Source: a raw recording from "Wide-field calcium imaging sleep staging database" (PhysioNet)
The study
A collection of GCaMP recordings from 12 mice at 16.81 Hz, in 10 s epochs scored by the authors as wake, NREM, REM or artefact. The database name indicates it was made for sleep staging from calcium imaging.

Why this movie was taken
It is one recording of many, from mouse Ms6. This minute was picked to hold a change of state if there was one, not for what it shows, so it may be uneventful. Authors' scores: REM sleep for 0-30 s, awake for 30-60 s. No stimulus or treatment is stated; the exact GCaMP line is not given. A single panel shows live widefield calcium imaging of the whole dorsal cortex, front apparently up; single cells are not resolved. Mid-grey is baseline, white +2.3%, black -2.3%; outside the brain is black. One contrast serves the whole movie. The signal is as processed by the authors; the whole-brain mean appears to have been removed, so shared slow waves are hidden and regions can look opposed. There are 504 frames over 60 s, each the mean of 2, enlarged 4-fold. Scale not recorded.

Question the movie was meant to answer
What spatial patterns of relative calcium signal appear across the dorsal cortex, and do they differ between the scored states?

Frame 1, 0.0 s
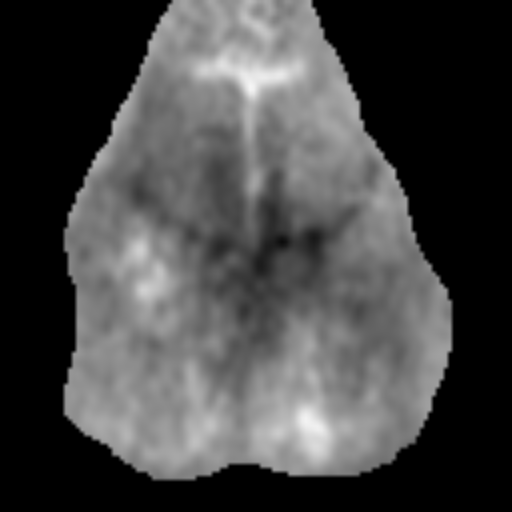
The dorsal cortex of a mouse is seen from above, from the olfactory bulbs at the front, through frontal and motor areas and the somatosensory fields at the sides, to retrosplenial cortex along the posterior midline and visual cortex at the back. GCaMP brightens when calcium enters active cells, so each point pools many cell bodies, dendrites and axons, probably mostly neuronal. Thalamic input, long-range and callosal connections normally make areas rise and fall together, often as mirrored pairs, while brainstem and basal forebrain modulators reset this coordination between sleep and waking. The recording asks whether that regional balance differs between REM and wake.

The mouse is scored as in REM. Medial cortex around the middle of the brain, probably posterior motor, limb somatosensory and anterior retrosplenial areas, sits below the brain-wide average on both sides. Lateral somatosensory cortex, perhaps whisker barrel cortex, is high in one hemisphere, and a posterior patch, probably visual, is high in the other, so activity is only partly mirrored. With the global mean removed, low does not mean silent. The bright T follows the sagittal sinus and the veins behind the olfactory bulbs, so it probably reflects blood volume or its correction rather than neurons; the narrow dark oblique bands may be partly vascular too.

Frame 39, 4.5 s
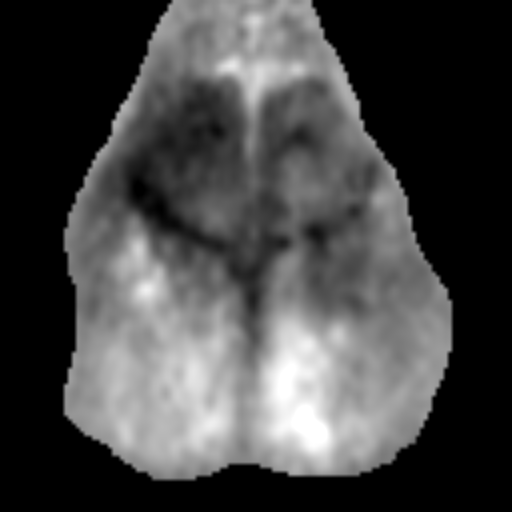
The cortex shifts its balance toward the back in two pulses. Medial posterior cortex, by its position probably retrosplenial with adjoining parietal and medial visual fields, rises modestly near 3 s, mainly in the hemisphere that already held the bright posterior patch. It subsides by 3.8 s, then rises strongly in both hemispheres by 4.5 s. Lateral frontal and motor cortex dips with each pulse, most deeply in the second and in the hemisphere with the weaker posterior rise, where it already sat below the brain-wide mean. Medial motor cortex on that side climbs toward the mean instead. Mean subtraction could deepen the lateral low but would not make neighbouring frontal areas move in opposite directions.

So quick and bilateral a rise suggests shared drive to posterior networks. In other mice, retrosplenial and visual cortex are most active in REM and peak about a second after pontine waves (PMC9653484). A phasic burst relayed from the pons is one possible source here, but that is a guess without electrical recordings.

The lateral somatosensory patch stays high throughout, so it takes little part in these pulses and may be sustained activity or a local signal offset.

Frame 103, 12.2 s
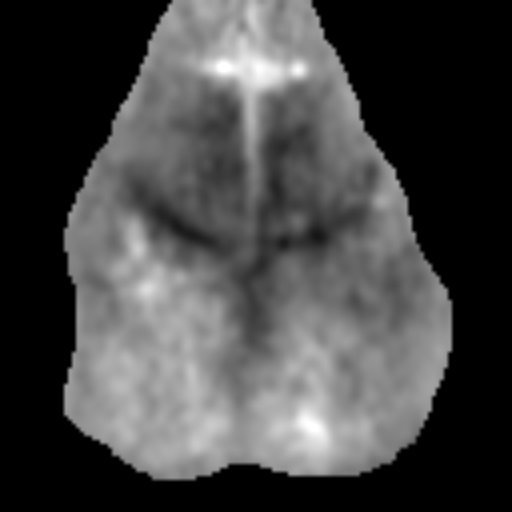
The posterior network's second pulse proves to be a plateau with two crests, then winds down over several seconds. Visual and probable retrosplenial cortex crest in both hemispheres near 4.7 s and again near 6 s, while frontal and motor cortex stay low. By 7 s the rise is fading, and by 9.7 s only a modest posterior bias remains. GCaMP usually decays within about a second, so this probably reflects continued or repeated firing; the single phasic burst I suggested earlier now fits less well than a cluster of bursts or a slower state of raised drive.

Lateral frontal cortex climbs part of the way back toward the brain-wide mean on both sides by about 10 s, then slips again over the next two seconds, while a strip beside the midline stays low. The sinus signal nearly vanishes at the posterior peak and is strong again by 8.3 s. Either mean subtraction or delayed blood flow could cause that.

The lateral somatosensory patch and a small caudal visual focus outlast the pulse, so both may be partly local offsets.

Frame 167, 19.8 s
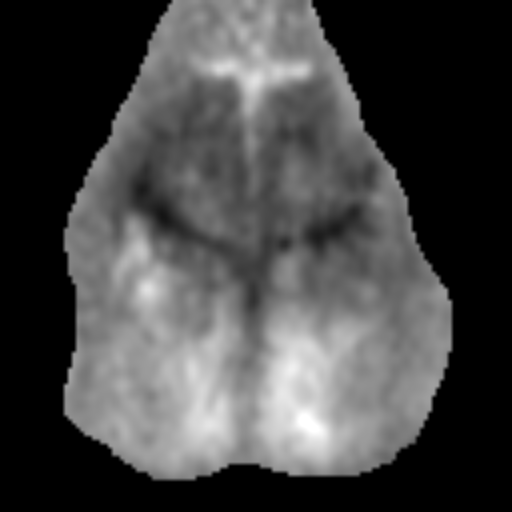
The posterior network switches on twice more while REM continues. By 13.5 s visual and probable retrosplenial cortex are high in both hemispheres and frontal and motor cortex is well below the mean. At 14.7 s the rise is strongest in a medial column around the caudal visual focus, and it fades by 16 s. The return of this pattern favours repeated bouts of shared drive over one long state, though its source remains unknown.

At 18.5 s mirrored patches of posterior motor or limb somatosensory cortex recover briefly toward the mean while posterior cortex is only modestly high. Callosal links or common thalamic input could pair them; sleep twitches are possible, but movement was not shown.

Within half a second a sharper bout follows. The medial posterior columns peak in both hemispheres at 19.0-19.2 s as frontal and motor cortex falls again on both sides, ending the brief recovery. By 19.8 s both changes are fading together. Frontal quieting has now accompanied each strong posterior bout, which fits real opposition between the two networks but also the arithmetic of mean subtraction; the movie cannot separate them.

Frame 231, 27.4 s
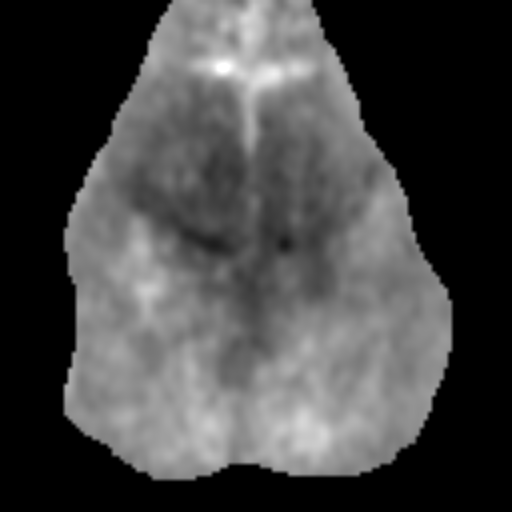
The posterior network winds down in steps while the mouse is still scored as in REM, and the cortex settles into a flatter pattern. Visual and adjacent medial columns fade by 21-22 s. They rise again weakly at 23.0-23.5 s, about equally in both hemispheres, so shared drive returns in a small bout. The hemisphere that led before then keeps the stronger column and its caudal focus until about 25.5 s, probably through continued local firing.

Frontal and motor cortex comes nearest to the mean at about 21 s. Medial parts then sink on both sides and stay low to 27.4 s, although the posterior peak has gone. This suggests that the two regions are not simply opposed, although mean subtraction could still trade the frontal low against broad, slight lateral and posterior highs.

By 26-27 s the caudal focus weakens and lateral somatosensory cortex opposite the bright patch rises to about the mean or slightly above, making the hemispheres more alike. The lateral somatosensory patch itself dims only slightly. The focus therefore contains a changing signal, whereas the patch still looks mostly like a steady offset. Posterior drive may be loosening before the scored awakening at 30 s, but slow blood-volume change could contribute.

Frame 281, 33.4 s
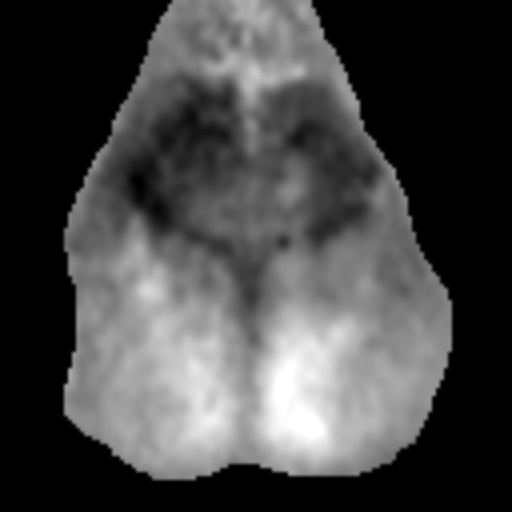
The posterior network switches on again just after the scored change to wake, so this pattern is not confined to epochs scored REM. Little shifts across 30 s itself: frontal and motor cortex stays moderately low and the caudal focus persists. By 31.4 s a medial visual and probable retrosplenial column rises, mainly in the hemisphere that led before. It narrows slightly at 32.4 s, then strengthens in both hemispheres by 33.4 s. Because scoring uses 10 s epochs, the first surge could still be late REM; arousal or visual input on waking could also drive it. In other mice, REM-like maps dominate REM but also occur in wakefulness, where the opposite map is about three times as common (PMC9653484).

Lateral frontal and motor cortex falls deeply on both sides by 33.4 s, while medial motor or limb cortex has moved back toward the mean. This differs from the medial low of late REM but closely repeats the bout at 4.5-6 s, so the same network is probably being engaged. Mean subtraction may deepen the lateral low, but cannot by itself create opposite regional changes, so frontal areas are probably regulated separately.

The sinus signal weakens again at the posterior peak. The returning surge argues against my suggestion that posterior drive was simply loosening before awakening.

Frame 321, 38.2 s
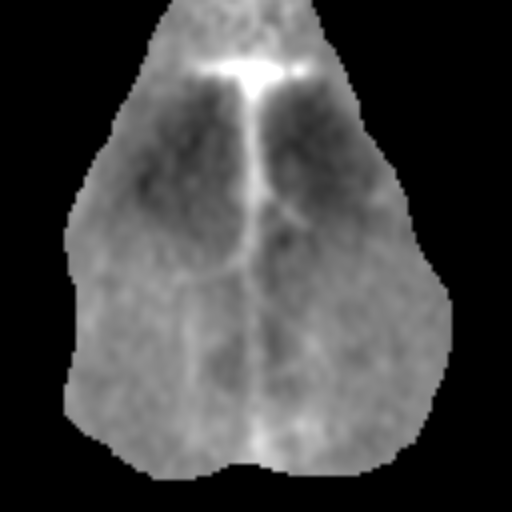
The posterior network keeps firing in bouts after the scored awakening, then abruptly loses its lead. Visual and probable retrosplenial cortex ease at 34.5 s, surge again at 35-36 s, and fall by about half within half a second. A last brief bout at 37.0-37.3 s is equal in the two hemispheres and reaches farther forward, probably into parietal or limb somatosensory cortex. By 38.2 s posterior cortex is almost at the mean, with medial patches slightly below it. This last drop is about as fast as GCaMP decay, so shared drive probably stopped rather than tapering. The lateral somatosensory patch and caudal focus weaken too, while frontal and motor cortex stays low but less deeply.

The sagittal sinus and a tributary vein flash at 36.9 s, just as the last bout begins, and by 38.2 s the sinus signal runs the whole midline with its tributaries. In other mice, blood volume is high in REM and reverses within seconds of waking (PMC7758068), so this may be a vascular sign of arousal, although movement or imperfect haemoglobin correction could contribute. The REM-like pattern may therefore have outlasted the scored boundary. The sinus was bright during the 35.8 s surge, so my link between posterior peaks and a weak sinus does not hold consistently.

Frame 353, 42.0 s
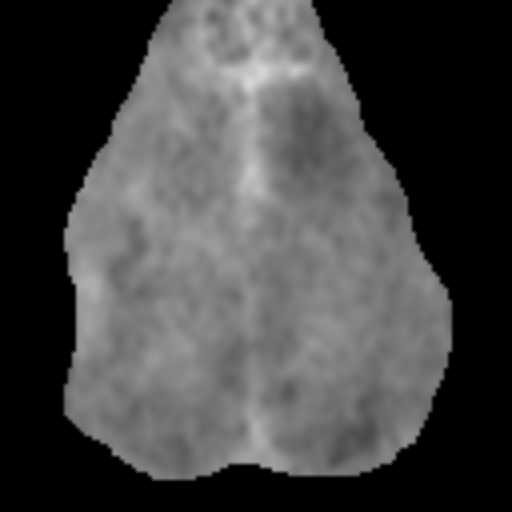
The cortex leaves the posterior-high, frontal-low pattern and reaches a much flatter balance about 12 s after the scored awakening. First comes one more, weaker bout: medial visual and parietal or somatosensory cortex rises from 38.8 s and peaks in both hemispheres at 39.2-39.4 s as frontal and motor cortex deepens. Its rise is about half that at 33.4 s and centres farther forward and to the side. The loss at 38.2 s was therefore a pause, not the end of shared drive as I suggested.

Visual cortex then fades, leaving a modest rise probably in medial somatosensory or parietal cortex. Frontal cortex begins to recover near 40 s in one hemisphere and only after 40.7 s in the hemisphere holding the now-lost caudal focus, where a remnant remains at 42 s. Arousal systems may be engaging cortex more evenly, but with the mean removed, flat means balanced, not quiet.

The dark oblique bands fade over the same seconds as the cortical contrast. The sagittal sinus and its tributaries peak at 40.1-40.8 s, about a second after the bout, and then fade. Because vessels and suture-like bands change along with cortex, a delayed vascular response or movement on waking could account for part of the flattening.

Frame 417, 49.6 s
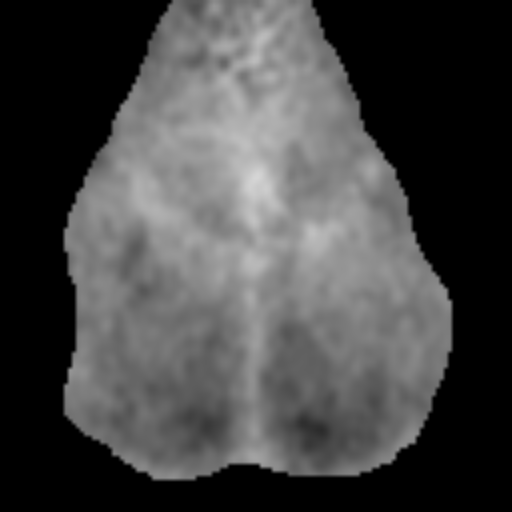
The cortex reverses its balance: visual and probable retrosplenial cortex, which led in REM and early wake, falls below the brain-wide mean, while motor and limb somatosensory areas rise slightly above it. First comes a last weak posterior rise. From 42.7 to 43.9 s parietal or limb cortex, strongest in one hemisphere, and then visual cortex edge above the mean as midline retrosplenial cortex dips. Frontal cortex sinks again, lowest at 43.7-44.2 s, but has mostly recovered by 47.1 s as visual cortex drops on both sides. The visual low eases slightly at 48.3 s, mainly in one hemisphere, then is broad and bilateral by 49.6 s. The brightest midline spot then lies where a tributary met the sinus in the earlier flare, so it is probably vascular rather than medial motor cortex.

This gradual switch may reflect waking drive to sensorimotor circuits, perhaps with movement, as posterior drive lapses. Mean subtraction leaves open which region truly changed.

The sagittal sinus and its tributaries flare from 43.7 s, peak at 44.4-44.6 s, then fade. The flare follows the weak posterior rise by about a second, much as at 40 s, so a delayed vascular response remains possible alongside movement. It peaks after the frontal dip has begun to recover, so it probably did not cause that dip.

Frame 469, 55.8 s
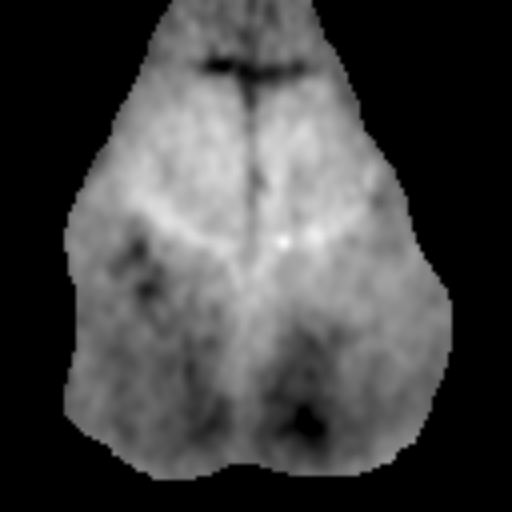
The cortex holds and deepens its reversed balance about 20-25 s after the scored awakening. By 50.7 s a broad bilateral rise covers frontal and motor cortex. It strengthens by 53.8 s and then persists with small fluctuations, while visual cortex and the neighbouring medial columns sink, most deeply around the caudal focus. In other mice, motor cortex is more active in wake and retrosplenial and visual cortex in REM (PMC9653484), so continued waking drive to frontal circuits is plausible.

Yet the map is almost an exact negative of the REM map. The caudal and lateral somatosensory foci are now low, the oblique bands behind motor cortex have turned from dark to bright, and the anterior sinus has turned from bright to dark. That narrow bands and vessels flip with cortex suggests that one slow factor, such as blood volume incompletely corrected, contributes much of this contrast. The slow reversal is therefore weaker evidence for neuronal change than the brief posterior bouts, which came and went within seconds.

The anterior sagittal sinus and the veins behind the olfactory bulbs darken from the front between 50.7 and 52 s. If wake lowers blood volume, as in other mouse work (PMC7758068), this opposite sign weakens my reading of the brightening at 38 s as such a fall.

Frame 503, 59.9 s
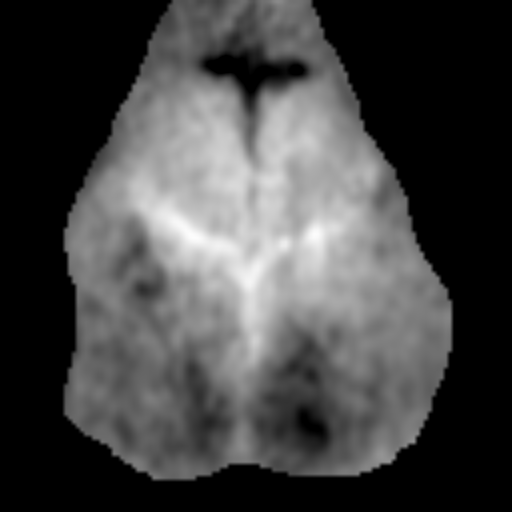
The cortex stays in its waking balance to the end of the minute: frontal and motor areas remain above the brain-wide mean, while visual and neighbouring medial cortex stays low in both hemispheres, deepest at the caudal focus. No posterior bout returns. Somatosensory cortex behind the motor areas brightens briefly in one hemisphere, but this is little more than flicker.

The sharper changes are probably not neuronal. The anterior sagittal sinus and its front tributaries darken further by 56.5 s and stay mostly dark. At 59.7 s the midline from motor cortex backward flashes bright for only about a tenth of a second, too brief for a GCaMP rise and decay and more like movement or a vessel shifting. It leaves the posterior midline and oblique bands as a Y at 59.9 s. That shape resembles the coronal and sagittal sutures meeting at bregma, so the bands probably reflect skull or dural vessels rather than cortical activity.

Across the minute, posterior bouts span REM and early wake, and the lasting reversal comes well after the scored boundary; one transition cannot show how typical that is.

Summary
Cortical areas are coupled by thalamic input and by long-range and callosal axons, while brainstem and basal forebrain modulators set their balance across sleep and waking. GCaMP reports calcium pooled over many cells, here relative to the brain-wide mean. During scored REM, visual and probable retrosplenial cortex rose in bilateral bouts (near 4.5-6, 13-15 and 19 s, and weakly at 23 s), the strong ones with frontal and motor cortex low. The bouts continued after the scored awakening at 30 s, with peaks near 33.4, 35.8, 37.2 and, more weakly and farther forward, 39.3 s, so shared posterior drive did not stop at that boundary. The cortex flattened by 42 s. From about 45-47 s visual cortex fell below the mean as frontal and motor areas rose, and this reversed balance lasted to the end. It may reflect waking drive, but the late map is nearly the exact negative of the REM map, sinus and suture-like bands included, so blood volume or another slow non-neuronal factor probably contributes much of it.

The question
The movie answers partly. Two main patterns appear, both roughly mirrored across the midline but stronger in one hemisphere. Posterior cortex is high with frontal cortex low at 19.2 and 33.4 s; the reverse holds weakly at 49.6 s and clearly at 59.9 s. REM showed only the first pattern, strong in bouts and weaker between them, as at 0.0 s. Wake showed both, so the 33.4 s map alone would not identify the state. The maps differ clearly between REM and late wake, but early wake resembles REM. In other mice, REM-like maps dominate REM and opposite maps are commoner in wake (PMC9653484), which agrees. A second REM-to-wake recording of this mouse shows the same order and similar timing, with a weaker reversal. Few transitions, 10 s scoring, mean removal and possible haemodynamic signal prevent a general conclusion. A local rise may also be another region's fall.

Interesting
1. Posterior bouts outlast the scored awakening by about 10 s, and in another REM-to-wake recording of this mouse the posterior-high map also faded only 5-10 s after the boundary. Cortex may keep a REM-like network mode into wake, the scored boundary may be early, or waking visual input may drive similar bouts. The 33.4 s bout closely matches the first REM bout, which favours one network. EEG, EMG and pupil recordings across many awakenings, in darkness, would separate these.

2. The caudal and lateral somatosensory foci are high in REM and low in late wake, and recur at the same sites in this mouse's other recordings. They could be small functional fields with strong state modulation, or spots where expression or vessels exaggerate the signal. Their flipping together with vessels and bands leans me toward the second. Retinotopic and whisker mapping, with calcium-independent fluorescence, would test this.

3. The anterior sinus goes from bright to dark while the suture-like bands do the reverse. Vessels or overlying tissue probably change blood content with arousal; in other mice blood volume is high in REM and reverses within seconds of waking (PMC7758068). I am moderately confident that this is not neuronal. Simultaneous reflectance imaging, motion tracking and GFP control mice would test it.

